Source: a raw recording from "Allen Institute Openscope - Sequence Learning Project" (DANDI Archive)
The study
Head-fixed mice on a running wheel passively watch three 2 s greyscale natural movie clips (A, B, C) while two-photon microscopy images four visual cortical areas at two depths each. It asks whether cortical neurons come to predict a learned sequence, and whether such prediction is common to several areas.

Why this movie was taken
It is one excerpt of many, not selected for its content, from a training session (three earlier ones on record), 13 min in, repeats 135-145 of 500. Awake female mouse 703102, 142 days old, Cux2-CreERT2;Camk2a-tTA;Ai93(TITL-GCaMP6f); lateromedial visual cortex (LM), 249 µm deep. GCaMP6f in upper-layer excitatory neurons brightens when a cell fires. Left: fluorescence, fixed contrast. Right: same field as dF/F against each pixel's median in this clip, black 0% to white +57%; flickering speckle is noise. Single plane, 1.19 µm per pixel; 142 frames, 0-59.32 s, about 0.42 s apart, each averaging four raw frames, so brief events are blurred and constant activity is absorbed into the baseline. Motion-corrected, smoothed; no bleaching correction. Clips run back to back in fixed order: A from -1.2 s, B 0.8, C 2.8, A 4.8, then one every 2 s. Running speed is 0 throughout.

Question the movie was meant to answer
Which cells, if any, change in fluorescence, when, and is there any consistent relation to the clips or their order?

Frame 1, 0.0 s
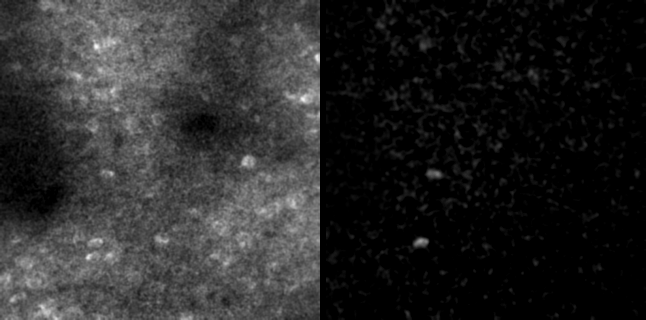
This is upper-layer cortex in LM, a higher visual area that receives much of its input from primary visual cortex. Excitatory pyramidal cells here integrate that feedforward drive with local recurrent, inhibitory and feedback input, and typically fire sparsely. When one spikes, calcium enters through voltage-gated channels and binds GCaMP6f. The indicator brightens quickly but dims over several hundred milliseconds, so each signal outlasts its spikes. Several somata appear as rings because the indicator fills cytoplasm and is largely kept out of the nucleus; the haze between them is probably neuropil plus out-of-focus cells. The large dark zones are probably shadows of overlying blood vessels.

The clips always run A, B, C, so the experiment can ask whether a cell follows one clip's content or comes to anticipate the next. With order fixed, timing alone will not easily separate the two.

Now, 1.2 s into clip A with the mouse still, the population is mostly quiet. Two soma-sized sources stand above their own baselines: one beside the large left-hand shadow and a stronger one in the cell cluster below it. Both probably fired recently, but one frame cannot tie that to A. The brightest round soma shows no rise, so its brightness reflects a high baseline, from strong expression or steady activity.

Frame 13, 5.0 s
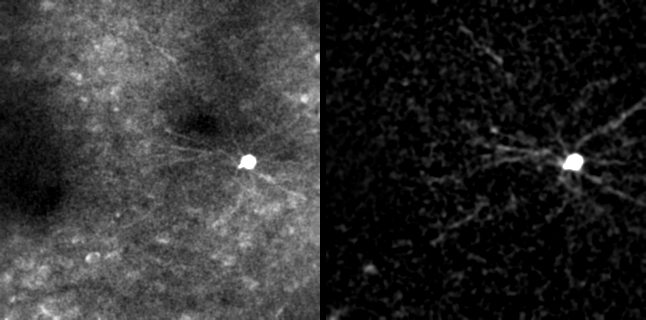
The population keeps firing sparsely, with different cells taking brief turns, until one neuron breaks away with a very strong discharge. The two cells active at 0.0 s have returned to baseline by 0.8 s. A pair beyond the left shadow rises at 1.7 s in clip B, several scattered somata at 2.5 s late in B, and one beside the bright round soma at 3.4 s in C.

By 5.0 s that bright soma, at baseline at 4.2 s, exceeds the +57% ceiling and its radiating dendrites light up. A burst of spikes probably propagated back into the dendrites, opening calcium channels there; local dendritic spikes may add to it. Its neighbours stay quiet, so this is not a population-wide event. The large rise shows that its indicator was not saturated at rest.

Clip A began at 4.8 s, so the burst could reflect A's onset, C's end, anticipation or spontaneous firing; only repeats can tell.

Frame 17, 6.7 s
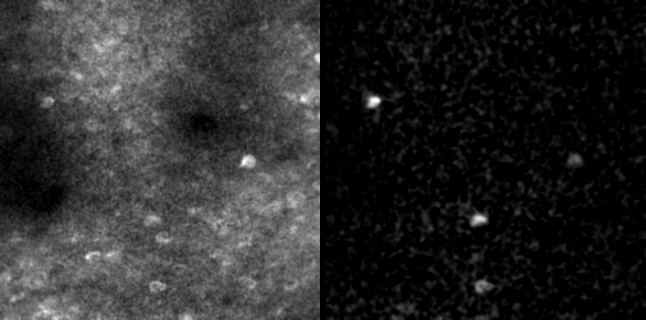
The strongly firing neuron is clearing its calcium while other cells take short, scattered turns through the rest of clip A. Its dendrites sink into the noise by 5.5 s, but its soma fades steadily and is still slightly raised at 6.7 s. Thin dendrites have more membrane per volume, so pumps probably empty them faster, though their smaller signal would also vanish sooner. The smooth somatic decline, without a second rise, suggests one burst followed by little firing.

This slow decay is informative: a similar burst at the previous A onset should still have shown at 0.0 s, and that soma was at baseline. So A's onset does not evoke a burst this large on every repeat.

A neighbour brightens at 5.9 s, then two somata nearer the lower cluster at 6.3 s, of which one persists. By 6.7 s, late in A, a cell beside the left shadow rises abruptly and another, weaker one lights up below. Whether these keep time with A needs further repeats.

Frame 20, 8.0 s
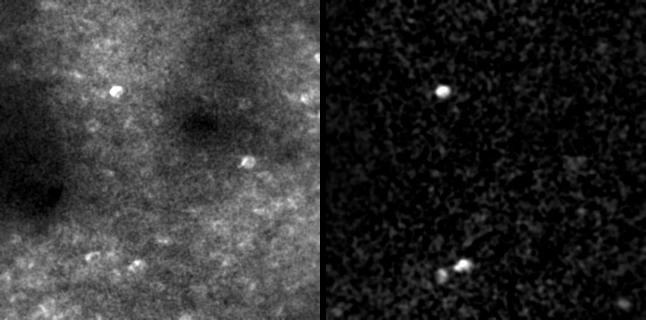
The active set turns over again as clip A gives way to B at 6.8 s, with no population-wide response to the switch. The three cells lit late in A, including the strong one beside the left shadow, are at or near baseline one frame later, at 7.2 s. They probably fired only a few spikes: GCaMP6f can dim that fast after a small calcium load, whereas the strongly bursting neuron needed about 3 s and reaches the noise only by 8.0 s.

At 7.2 s, 0.4 s into B, a small soma below and beyond the round soma rises clearly, to about +36%, and has nearly faded by 8.0 s. It also rose faintly at 1.3 s, at this phase of the previous B, so it may respond briefly to B's opening. At 7.6 s one soma between the two shadows and another in the lower cluster rise, then both climb steeply by 8.0 s, when a weaker source appears beside the lower one. This stepwise growth suggests that they kept firing, so calcium accumulated. The upper one is the same soma that peaked at 2.1 s in the last B, again about 1.2 s into the clip, so visual drive is plausible; the next B, near 13-14 s, will test both.

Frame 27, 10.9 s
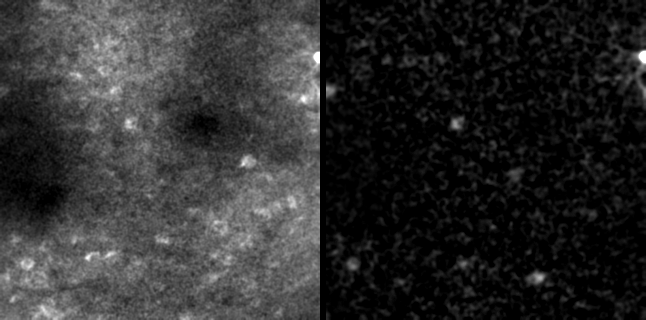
A second neuron, this one at the field's right edge, discharges strongly just as C gives way to A (due at 10.8 s). At baseline at 10.5 s, its soma and radiating processes are lit by 10.9 s, so calcium probably entered soma and dendrites together, as in the 5.0 s burst. The neuron that burst then shows no rise now. Two different cells at two A onsets could be coincidence, and so early a signal leaves little time for visual drive, so firing may have begun late in C.

Before this, the pair that climbed in B fades from 8.4 s, while the lower one's neighbour peaks then and is nearly gone by 8.8 s. Few cells fire early in C, but about eight rise modestly at 10.1 s, mostly in the lower cluster, perhaps sharing input. Among them the lower soma from 8.0 s returns, still raised at 10.5 s, so its activity is not confined to B.

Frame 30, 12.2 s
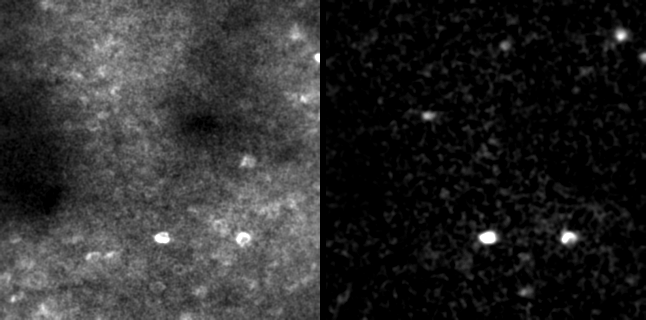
Clip A now coincides with strong firing in two somata of the lower field, recruited one after the other. The first exceeds the ceiling by 11.4 s, about 0.6 s into A, and is still there at 12.2 s. A single short burst should be dimming by then, so it probably keeps spiking. The second, to its right, jumps up only at 12.2 s, its ring shape marking calcium in the cytoplasm around an indicator-poor nucleus. The lag argues against one synchronous input. Neither shows lit dendrites, which may lie outside this plane.

Elsewhere, a soma near the upper right corner builds over 11.4-12.2 s, while one at the bottom flashes only at 11.8 s. The right-edge neuron loses its processes by 11.4 s but its soma dims slowly, repeating the faster dendritic clearance of the first burst.

Such a strong pair was not noted at this phase of the two earlier A clips, so a fixed A response is unsupported; the next A, near 17.4-18.2 s, will test it.

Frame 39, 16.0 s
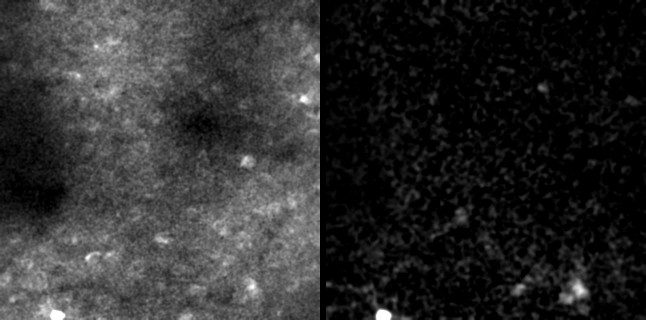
The two somata that dominated late A now part ways. The right one is down to about +18% by 12.6 s, so it probably fired only briefly. The left one stays at the ceiling then, and is weak by 13.5 s, suggesting that sustained spiking stopped near the A-to-B change at 12.8 s. A soma beside the right one takes over, rising at 12.6 s while A still runs and peaking at 13.0 s, so its firing began before B. The right-edge neuron finishes its slow fade too.

At 13.5 s, 0.7 s into B, a soma below the round one fires strongly and about five others rise modestly, most in the lower half. They are largely gone by 14.3 s, when a new one lights near the left edge. The pair that climbed together in the previous B stays quiet, and the small soma that answered B's opening at 7.2 s shows only a faint rise at 13.0 s. B responses, if any, therefore vary greatly between repeats.

The population is then nearly silent until, between 15.6 and 16.0 s in C, a soma at the bottom edge exceeds the ceiling, with a faint thin process that may be its dendrite. Several cells in the lower right glow moderately with it. Strong discharges are thus not confined to A or its onset, favouring sparse, irregular firing for most cells.

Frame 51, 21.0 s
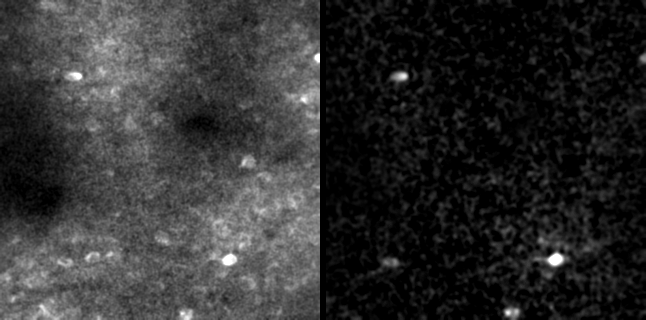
Firing stays sparse and passes from cell to cell, and the next A does not bring back the strong pair of 11.4-12.2 s. A ring-shaped soma in the lower left cluster is bright at 16.8 s, as A begins, dims by 17.7 s, is bright again at 18.5 s and weakly raised at 21.0 s in C. These separate bouts favour no single clip. A compact source beyond the left shadow also fires strongly at 18.1 s, 1.3 s into A, with a short process beside it. Neither earlier A-onset burst is matched at 16.8-17.7 s.

The right-edge neuron that discharged at 10.9 s fires again, this time at the ceiling from 18.9 s, just as B begins, until about 20.6 s. It is therefore not tied to A's onset. The small soma below the round one shows a faint rise at 19.4 s, early in B for the fourth time running. By 19.8 s the soma above the left shadow rises, reaching the ceiling by 20.2 s; it also fired at 2.1 s, at this same phase of B, so a recurring B response is possible. Both strong cells are dimming by 21.0 s, probably as spiking stops and pumps clear calcium. The joint B rise of 8.0 s is absent again.

By 21.0 s, 0.2 s into C, a lower right soma discharges strongly, with a faint process that may be its dendrite. It could have started late in B.

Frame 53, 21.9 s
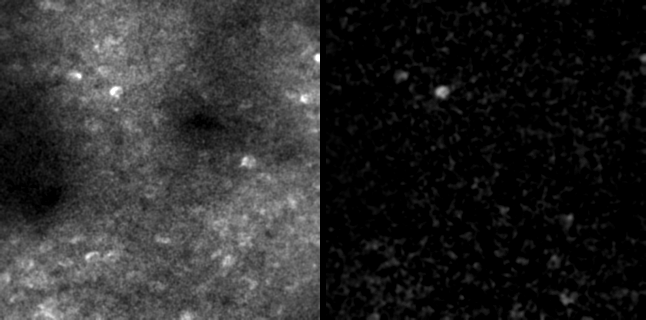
The population quiets through the first half of C, with one cell taking over as the others clear calcium. The strongly firing lower right soma drops from the ceiling to a moderate signal by 21.5 s and is almost at baseline by 21.9 s, its process already lost at 21.5 s. This takes about 0.9 s, against roughly 3 s for the 5.0 s burst, so it probably fired a shorter burst that loaded less calcium. The bottom-edge soma and the lower left ring-shaped soma fade too, while the two cells that peaked in B remain only weakly raised.

At 21.9 s, the soma between the shadows brightens, though it was quiet at 21.5 s. It has therefore just fired, about 1.1 s into C. This is the neuron that rose about 1.2 s into B at 2.1 and 8.0 s, so it is not exclusive to B; it may have a preferred moment in each clip, or be firing spontaneously. At this phase of the two previous Cs, about eight modest cells and then a bottom-edge soma were active, so no population response to C recurs. The fieldwide speckle weakens because the whole image dims by 2-3%, vessel shadows included, so it should not be read as a fall in local neuropil activity.

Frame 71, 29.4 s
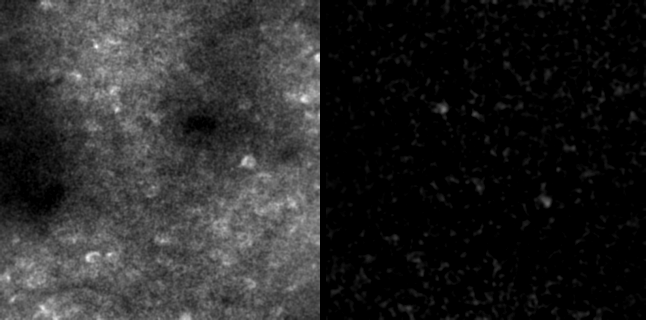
Two neurons that burst in earlier A clips fire again around this A, and B brings back two cells at their earlier moments. The round soma is already rising at 22.7 s, as C ends, and by 23.1 s, 0.3 s into A, exceeds the ceiling amid a faint halo of processes, probably its dendrites. It is nearly clear by 24.4 s, sooner than the first time, so probably fewer spikes loaded less calcium. It made no such burst at the A onsets of 10.8 and 16.8 s, nor by 29.4 s, so this timing is unreliable. Late-C drive, anticipation and A's onset cannot be separated.

A lower central soma reaches the ceiling with it; this is the left member of the pair that fired in A from 11.4 s. It falls almost to baseline by 25.2 s, in B, then jumps up again at 25.7 s, so it fired two separate bouts. A left-edge soma fires around 24.4 s.

At 25.2 s, 0.4 s into B, the small soma below the round one rises again, its fifth B in a row. At 26.1 s, 1.3 s into B, the soma above the left shadow exceeds the ceiling, as it did at this phase at 20.2 s, and another in the upper field fires strongly with it. Recurring drive from B now looks likely for both earlier cells. C is then mostly quiet, with one right-hand soma lit at 27.3 s and two weak sources by 29.4 s.

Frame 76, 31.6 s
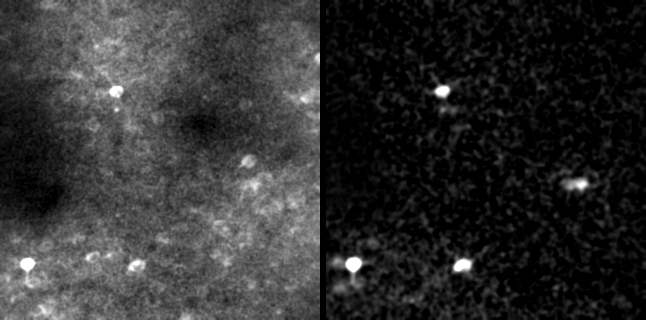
Two neighbouring neurons in the lower left cluster fire strongly late in clip A, and a different set of cells follows in B. Both somata, at baseline at 29.9 s, exceed the ceiling at 30.3 s with thin processes lit, probably dendrites invaded by back-propagating spikes. Shared input or mutual excitation could explain this joint rise, but averaging hides any short lag. The compact source beyond the left shadow is lit at 29.9-30.3 s, as it was at this phase of A at 18.1 s.

The pair then separates. By 31.1 s, just into B, the lower soma is nearly clear and the upper one has dropped to about +30%; only the upper returns to the ceiling at 31.6 s, so its second bout begins within B. Its partner's faint rise may be weak firing or spillover.

The small soma below the round one rises at 31.1 s, 0.3 s into B, now for the sixth B in a row. By 31.6 s, 0.8 s into B, the soma between the shadows and the one right of the cluster have both risen: these are the two that climbed together at 8.0 s, close to the same phase. The broader source at right matches the soma that fired strongly early in B at 13.5 s. Common drive by B is therefore likely, though the pair was quiet together in the three Bs between. A bottom ring-shaped soma fires only around 29.9 s.

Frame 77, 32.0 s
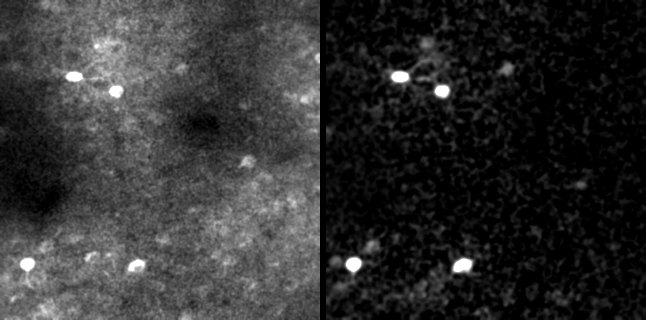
Strong firing in B now spreads to a fourth neuron, making this the largest group of strong discharges noted so far. By 32.0 s, 1.2 s into B, the soma above the left shadow has gone from baseline to above the ceiling. It fired at this same moment of B at 2.1, 20.2 and 26.1 s, so this is its fourth B out of six and a recurring, though not guaranteed, response. A thin process reaches away from it and a short segment lies between it and its active neighbour, probably dendrites filling with calcium as spikes back-propagate, though either cell could own the segment.

That neighbour, the lower left soma and the one right of the cluster all stay at the ceiling. They may still be spiking, but clipping could hide early decay after large bursts. The broader source at right has almost vanished within one frame, so it probably held only a small calcium load.

The staggered recruitment, at least 0.4 s apart, fits cells preferring different moments of B, or recurrent spread between neurons. Three of the strong cells have earlier B counterparts, but not together, so a brief rise in local excitability may have added to the clip's drive. Most cells remain quiet.

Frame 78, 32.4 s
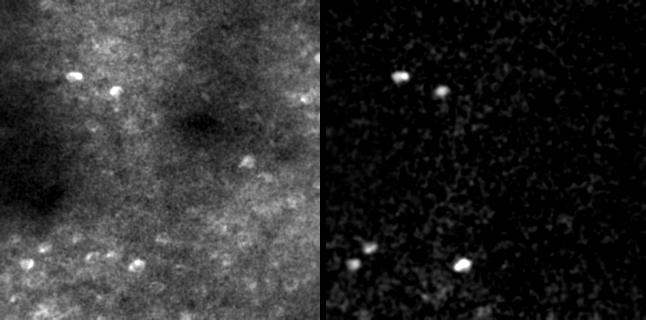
The group discharge is ending while B still runs, 1.6 s in, so the neurons stop at different times rather than holding a response to the clip's end. The two somata beyond the left shadow drop from the ceiling. The one recruited last, by 32.0 s, stays brighter than its neighbour, which was already active at 31.6 s. The process and the segment between them have sunk into the noise, the rapid dendritic loss seen after earlier bursts. The lower left soma has dimmed even more, so its second bout has probably ended.

The soma right of the cluster stays near the ceiling, suggesting either continued spiking or a larger calcium load. Close above the fading lower left soma, a weakly raised neighbour strengthens, so it has probably just fired. Two weak sources in the upper field have vanished. Recruitment therefore continues locally as most of the group clears calcium, which fits a brief overlap of separate bursts better than a lasting shared state.

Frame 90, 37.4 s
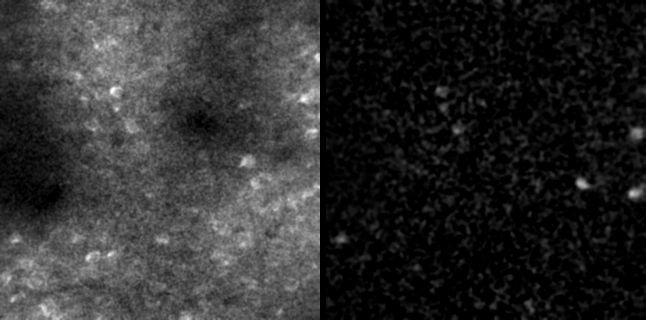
The B group finishes clearing calcium, and sparse firing resumes with other cells. By 33.2 s, 0.4 s into C, its somata are at or near baseline. The one right of the cluster dips then too, but climbs back to nearly +30% over 33.7-34.5 s, so it probably fired weakly again in C rather than just clearing. The compact source beyond the left shadow also rises at 33.2 s, having fired before in A, so it favours neither clip.

A ring-shaped soma at the bottom is bright at 34.9 s as A begins, much dimmer at 35.3 s, above the ceiling at 35.8 s and gone by 36.6 s, so it fired two short bouts. Late in A, a neuron near the right edge, well below the one that discharged at 10.9 s, and a left-edge soma fire. The former's oblique streak may be a dendrite; both cells are dimming by 37.4 s.

At 37.4 s, 0.5 s into B, the soma between the shadows rises again, but weakly. A stronger rise comes from the right-hand soma that was the broader source at 31.6 s and also fired early in B at 13.5 s, so two cells of the previous B group recur. Another soma near the right edge lights with them. The small soma below the round one shows no rise, its first missed B opening.

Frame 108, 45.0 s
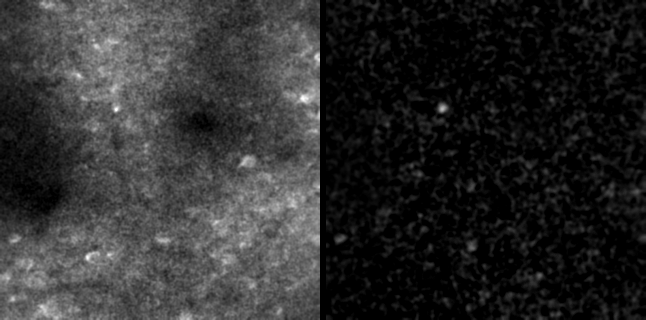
LM keeps firing sparsely, and the large B discharge does not recur as a group in this B or the next, although single cells keep their timing. At 38.7 s, late in B, nearly every soma is at baseline; only branching processes at the right edge stay weakly lit. By 39.5 s, 0.6 s into C, a soma beside them exceeds the ceiling and fades by 40.4 s, so they may be its dendrites. The soma between the shadows rises at 40.0 s, 1.1 s into C, as at 21.9 s, and so is not tied to one clip. In A, a left-edge soma rises at 42.1-42.5 s, as it did late in A at 24.4 and 36.6 s, and a bottom ring-shaped soma is raised at 41.2 and 42.5 s. The round soma again skips A's onset.

At 43.3 s, 0.4 s into B, the small soma below the round one rises again after its missed clip. A lower right soma and one at the bottom are already firing strongly, and by 43.8 s the compact source beyond the left shadow joins them. The last has also fired strongly in A at 18.1 s, so the set is not a fixed B response.

By 45.0 s, just into C, the bottom and lower right somata are dark. The compact source fell to about +20% at 44.6 s but is back near +30%, suggesting renewed weak firing.

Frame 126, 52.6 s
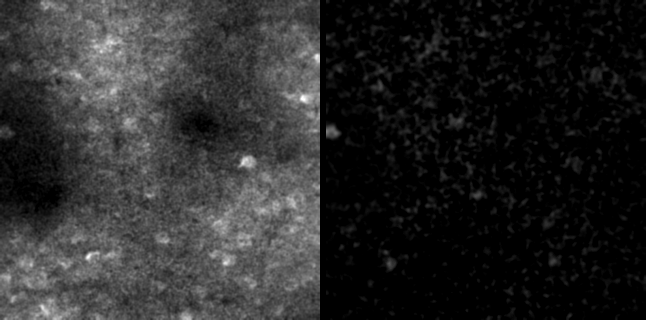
LM keeps passing brief activity among small sets of cells, and two of these sets light late in C. At 46.3 s the soma between the shadows lights just above the fading compact source. A faint tail joins them, but the compact source has fired strongly while this soma was quiet, so it is probably a separate cell. At 46.7 s, 0.2 s before A, three somata fire together: one above the left shadow, one just above the round soma, and the strongest between the shadows. The last also lit across the C-to-A change at 10.5-10.9 s, so late-C drive or anticipation is possible.

The round soma rises only faintly at 47.1 s. At 47.5 s two right-hand neurons fire; the one near the upper right corner lies about 20 µm from the cell active there at 12.2 s, so it is probably a different neuron. By 48.8 s both are near baseline.

At 49.2 s, 0.3 s into B, the small soma below the round one rises again. At 50.1 s, 1.2 s into B, the soma above the left shadow fires, its fifth B at this moment, with a stronger left-edge neighbour, the lower central soma and two smaller sources. All are dark at 51.3 s.

At 52.2 s, late in C, the right member of the 12.2 s pair fires strongly, so it is not confined to A. At 52.6 s only a left-edge soma clearly glows, so no population-wide anticipation appears.

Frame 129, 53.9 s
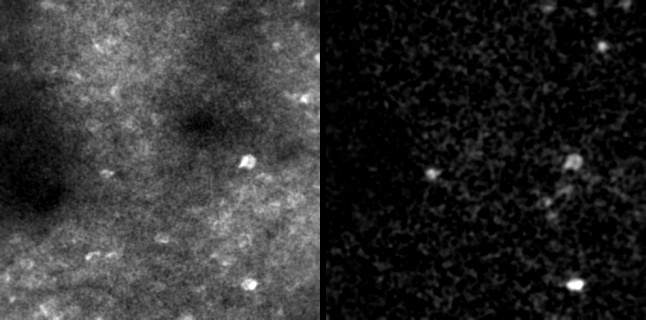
A small set of LM neurons becomes active as clip A (from 52.8 s) proceeds, after a brief lull at 52.6 s. The round soma that burst near A's onset at 5.0 and 23.1 s rises again, but differently: it is faintly raised at 53.0 and 53.4 s, then climbs clearly by 53.9 s, 1.1 s into A, while staying below the ceiling. Calcium is probably accumulating from modest firing rather than one strong burst. With the faint rise at 47.1 s, every rise of this cell so far has begun within about 0.3 s of a C-to-A change. That makes a link to this point of the sequence plausible, but it has skipped more As than it has joined, so any onset response or anticipation is unreliable.

A lower right soma, the one that fired strongly in B at 43.3-43.8 s, lights by 53.4 s and approaches the ceiling by 53.9 s, so it is not confined to one clip. Two others, beside the left shadow and near the upper right corner, jump up only at 53.9 s. The first is the soma lit at 0.0 s, also about 1.1 s into A. The corner cell lies about 20 µm from the one active at 47.5 s and is probably another neuron. Weak patches below the round soma could be its dendrites or neighbouring cells. The staggered onsets favour separate drives over one synchronous input.

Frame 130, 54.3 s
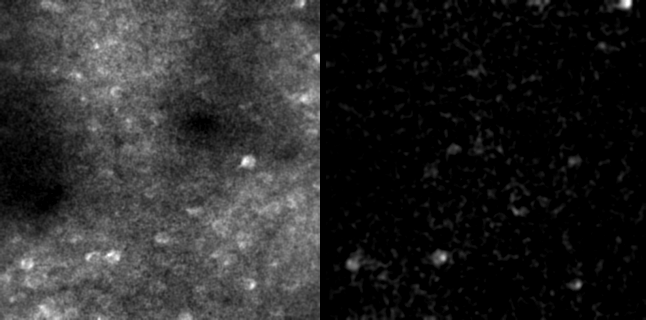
The active set turns over again late in clip A (1.5 s in): all four cells that stood out at 53.9 s lose signal together as others take over. The round soma falls to a faint rise within one frame, and the cells beside the left shadow and near the upper right corner almost vanish. They probably fired only briefly and held modest calcium loads. The lower right soma, previously near the ceiling, keeps a weaker signal, consistent with a larger load still being cleared. The whole field also dims by about 3%, vessel shadows included, which is too little to explain drops of 20% or more.

Nor can it explain the new rises: a soma at the top right edge fires strongly, while one in the lower left cluster and another to its left brighten moderately. The leftmost is the upper soma of the pair that burst at this same phase of A at 30.3 s. The other lies away from the ring-shaped cell that fired late in A at 18.5 s and is a different neuron. So cells of this cluster do fire late in A, but mostly different ones on different repeats, and the leftmost also fired in B, which argues against strict selectivity.

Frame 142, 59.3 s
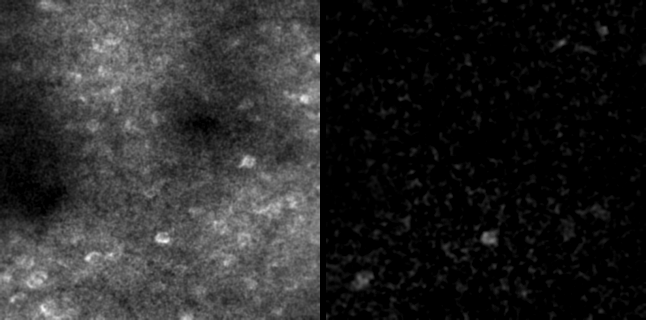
Sparse, changing activity continues to the end of the clip, with no population response to the last B, C or A, but the two cells that favoured B do so again. At 54.7 s, late in A, a soma beside the left shadow fires strongly, next to the one active at this phase at 6.7 s. At 55.1-55.5 s, 0.2-0.6 s into B, the small soma below the round one rises, completing nine of ten B clips, three of them faintly. At 56.0 s, 1.1 s into B, the soma above the left shadow fires, its sixth B of ten at this moment. The lower right soma rises with it after dimming at 54.7 s, probably a second bout.

Both are dark at 56.8 s, when one lower central soma glows. By 57.6-58.1 s in C several scattered somata rise, including the right member of the 12.2 s pair, and only that one and a bottom-edge cell linger at 58.5 s. At 58.9 s, as C gives way to A, the soma between the shadows that fired at 46.7 s lights again. At 59.3 s two other lower somata are weakly active and the round soma shows no rise.

So most neurons fire irregularly, but a few keep step with the clips. Neurons in V1 likewise answer movies with precisely timed but stochastic spiking episodes (PMC8397750). With the order fixed, a response to B cannot be told from one to the A-to-B change or its anticipation.

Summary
In LM, upper-layer excitatory neurons combine feedforward, local and feedback input and usually spike sparsely. Spiking admits calcium, GCaMP6f brightens, and the signal fades as pumps clear the calcium. Over 59 s, small, changing sets of cells fired while most stayed near baseline. The bright round soma burst at 5.0 s with its dendrites lit and cleared over about 3 s. It burst again at 22.7-23.1 s and rose moderately by 53.9 s. A right-edge neuron discharged at 10.9 s as A began and at 18.9-20.6 s in B. Two lower somata were strongly active by 12.2 s in A. The largest group came in B: four somata were at the ceiling by 32.0 s, began to dim by 32.4 s, and never recurred as a whole. Beneath this irregular firing, a few cells returned at the same moment of a clip. Most clearly, a small soma below the round one rose early in nearly every B, and a soma above the left shadow fired about 1.2 s into most Bs.

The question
The movie answers it largely. It shows which cells changed and when, and for a few it shows a consistent relation to the clips. The small soma rose 0.2-0.5 s after B began in nine of ten Bs (faintly at 1.3, 13.0 and 19.4 s; clearly at 7.2, 25.2, 31.1, 43.3, 49.2 and 55.1 s), missing only the B from 36.9 s. The soma above the left shadow fired 0.9-1.3 s into six of ten Bs (2.1, 19.8, 26.1, 32.0, 50.1 and 56.0 s) and only once elsewhere, at 9.7-10.1 s in C. Such alignment is far beyond chance for the first cell; in a random-order session from the same mouse, imaged in another plane, no cell locked comparably to an arbitrary 6 s cycle. Most other cells, including the lower pair, were not tied to one clip. The round soma's rises all began near a C-to-A change, but it joined only four of ten. No population-wide response or anticipation appeared. Whole-field brightness varied by 1-3% with the clips, vessel shadows included, so stray or diffuse light may contribute and it is not read as local neuropil. Fixed order cannot separate B's content from its predictability, and black at 0% hides decreases.

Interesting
1. The small early-B soma responds soon enough after B begins to be driven by its opening frames, yet the A-to-B change or a learned expectation would look the same. I am confident of the timing and not of the cause. Following this cell into the random-order session, where B follows other clips or grey, would separate these.

2. Dendrites lit with the soma in the strongest bursts but faded sooner (5.0-6.7 and 10.9-11.4 s). This probably reflects back-propagating spikes and faster dendritic clearance, although weaker dendritic signal would also vanish earlier. I am moderately sure of the pattern and less sure of its cause. Faster imaging with dendritic regions, or paired electrical recording, would help.

3. Two cells light around the C-to-A change: the round soma (5.0, 22.7, 47.1 and 53.0 s) and one between the shadows (10.5-10.9, 16.8, 46.7 and 58.9 s, weakly at 16.8 s). Some of these rises begin just before A, which could be anticipation, late-C content or chance; confidence is low. Averaging all 500 repeats at the full frame rate, then comparing C followed by A with C followed by grey, would test this.

